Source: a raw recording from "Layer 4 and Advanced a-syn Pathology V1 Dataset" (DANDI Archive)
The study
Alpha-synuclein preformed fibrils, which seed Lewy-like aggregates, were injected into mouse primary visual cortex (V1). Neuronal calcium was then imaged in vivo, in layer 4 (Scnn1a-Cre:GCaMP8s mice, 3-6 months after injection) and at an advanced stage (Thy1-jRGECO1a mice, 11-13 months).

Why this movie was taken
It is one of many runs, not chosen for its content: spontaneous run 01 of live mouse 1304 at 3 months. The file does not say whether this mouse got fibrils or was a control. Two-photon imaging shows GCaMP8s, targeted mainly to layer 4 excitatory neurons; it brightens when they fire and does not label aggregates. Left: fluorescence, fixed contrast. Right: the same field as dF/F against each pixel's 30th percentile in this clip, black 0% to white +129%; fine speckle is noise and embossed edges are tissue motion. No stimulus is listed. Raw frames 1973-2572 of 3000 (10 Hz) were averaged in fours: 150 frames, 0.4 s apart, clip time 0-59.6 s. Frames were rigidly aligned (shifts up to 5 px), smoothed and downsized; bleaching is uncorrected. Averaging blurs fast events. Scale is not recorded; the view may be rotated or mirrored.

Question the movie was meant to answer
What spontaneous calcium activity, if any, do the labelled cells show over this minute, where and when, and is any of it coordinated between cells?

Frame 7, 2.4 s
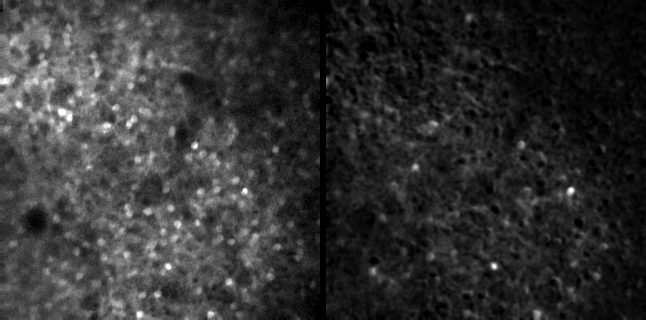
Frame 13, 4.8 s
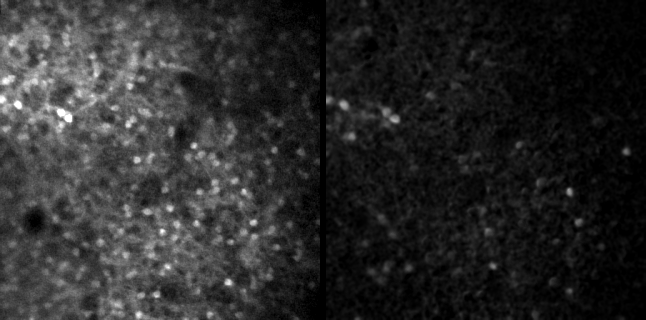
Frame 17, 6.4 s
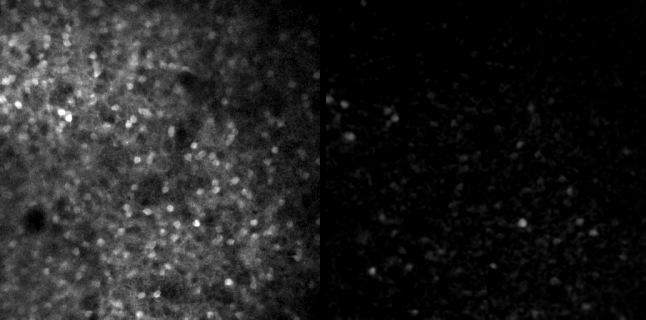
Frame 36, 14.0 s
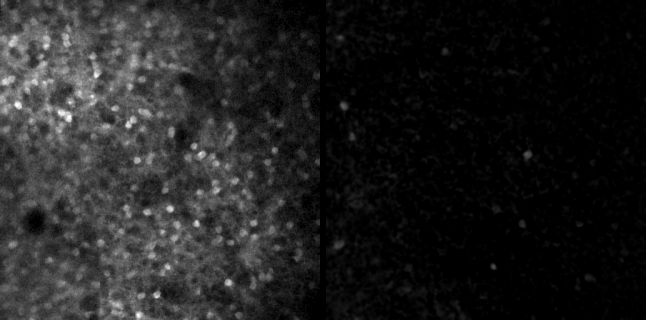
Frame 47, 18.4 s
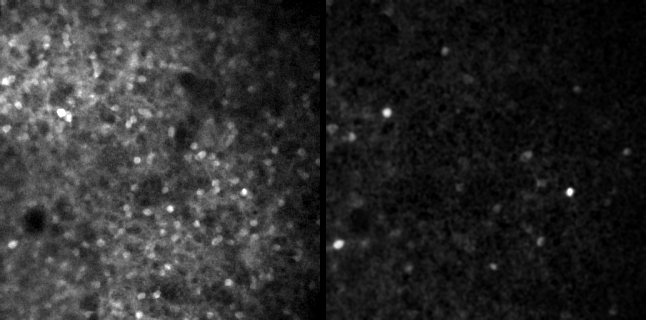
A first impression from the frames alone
Neurons that fire around, but not during, the sustained population state. Seen: the first soma of the close pair is bright near 2-3.6 s, 17.6-18.4 s, 31-36 s and again from 57.6 s, but not in the sampled frames from about 38 to 52 s, when the field is most active. Its touching neighbour bursts at 53.2 s, just as most others stop. Inference: these cells may belong to an assembly that competes with, or is inhibited during, the sustained state, so the population may switch between assemblies rather than only go up and down. The cells were chosen after viewing and there is only one long state.

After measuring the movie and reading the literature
Two touching neurons paused during a busy spell
One mouse visual-cortex neuron really did fall silent while many others stayed active for about 15 seconds, and its neighbour switched on as they stopped, but this single episode gives no reliable sign that the two belong to a group competing with the rest.

The decisive test, whether A is silent in other sustained states, cannot be run: this excerpt holds one such state, and no other movie matched the field. What follows is two cells and one event.

What was seen is real. A is bright at 2-4, 17-19 and 31-37 s, silent (dF/F 0.04) from 38 to 52 s, and active again from about 53-55 s, earlier than stated. Its touching neighbour B switches on at 52.8 s, dendrites included, as the field quietens. The cells are resolved from each other and the tissue around them changes far less. Averaging four frames blurs only sub-second events, and rigid alignment leaves small residual motion, so neither makes a 15 s silence. Excerpting matters more: one minute cannot show whether the pattern recurs.

The reading that they belong to a competing assembly is not supported. Over the minute A's coupling to the other active cells is 0.04 and B's 0.09, mid-range for time shifts; 1 of 94 cells is significantly negative. Before the state A goes along with the others (r 0.60) and is not opposed to the state's core cells (r +0.18). It also fires while the state builds. In that window 29 of 94 cells were silent, fewer than chance (31-47). As the state ends 17 cells fall and 5 rise, and five risers is ordinary (median 4). In 0 of 5 other movies were more cells than chance silent in the busiest 10 s.

Several results go against this reading. Only 5% of time shifts leave A so silent in that window. A against the core gives r -0.33, p 0.008, with 19 negative and 11 positive partners, more than chance. During the state the two move steeply opposite (-0.78 to -0.85) and afterwards too. But A and the core were both chosen from this window; 2 of 64 cells pass where 3.2 are expected, and the whole-clip value is -0.19, p 0.19, without neuropil subtraction. Two other movies have slightly more negative pairs than chance. The test misses half of weak implanted cases.

Cause is untested. A tracks one motion-like index but not another, and no behaviour is recorded. Slow positive and negative coupling to arousal is established (PMC6458908; PMC9512619), and the record reports no such analysis. Best inference: an ordinary episodic neuron and one chance alignment. The mouse's treatment is not stated, so nothing here bears on pathology.

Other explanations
1. A competing assembly, or inhibition of A specific to the sustained state. About 10%. For: the 'against' items above, and B switching on as 17 of 94 cells fall. Against: positive coupling before the state; ordinary number of risers at its end; 2 of 64 opposed cells, 3.2 expected. A's positive partners mainly share 31-37 s and mostly barely respond at 17-18.8 s, so no repeating set is shown. The needed test, a second sustained state, cannot be run. Inhibition was not measured.

2. A published kind of behaviour: phasic or opposite coupling to arousal or movement. About 15%. For: A tracks image decorrelation (r 0.43, p 0.008) and field neuropil (r 0.34, p 0.055). Against: block displacement gives r 0.00, p 0.50, and the decorrelation index also falls when neuropil brightens. No behaviour is recorded, so the needed test cannot be run.

3. Optical or processing artefact as the source of the on/off pattern. About 5%. Against: >1 dF/F in each cell with the ring within 0.25; dendrites lit with B. Neuropil subtraction does make part of the whole-clip negative correlation.

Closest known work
Nearest: PMC6458908 (passages opened), mouse medial prefrontal spiking on infraslow scales. Phases relative to slow population/arousal signals cluster about pi apart, consistent with positively and negatively arousal-coupled groups, and it states that Vinck 2015 and Stringer 2018 reported both kinds in V1. Same: slow timescale, cells out of phase with the population. Differs: electrophysiology with pupil, many cells, 1000 s records, tested across halves. Left as new here: nothing established; only an untested layer 4, single-episode example.

PMC9512619 (passages opened): mouse visual cortex calcium imaging including layer 4 and Scnn1a; active, phasic, depressed (21.3%) and neutral cells around fidgets. Same: preparation and cell type, some cells falling as others rise. Differs: aligned to many recorded fidgets.

PMC11015011 (passages opened): layer 2/3 V1 'offsembles' inactivated while onsembles fire. Differs: stimulus driven, sub-second, repeated.

PMC13503742 (passages opened): deep-layer V1 choristers and soloists. Differs: electrophysiology, NREM sleep.

PMC8643497 (passages opened): fibril-injected mice, layer 2/3 somatosensory, raised activity and synchrony. Differs: no competing groups in the passages read.

PMC8376248 (not opened beyond the search abstract): long-term ensembles in V1 layer 2/3.

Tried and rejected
First segmentation merged A and B into one ROI; replaced by separate ROIs. Motion as the driver of A looked good with the decorrelation index (p 0.008) but a block-displacement measure did not support it (p 0.50); the first displacement script failed and was rerun. Matching this field in three other movies failed. The split of 3000 frames proposed by the reader cannot be run, since only raw frames 1973-2572 are available; within the clip the two halves do not agree (r -0.16, no cell negative in both). After the first draft I added hold-out tests of A outside the state, the number of risers at its end, and silent cells in the busiest 10 s of all six movies.

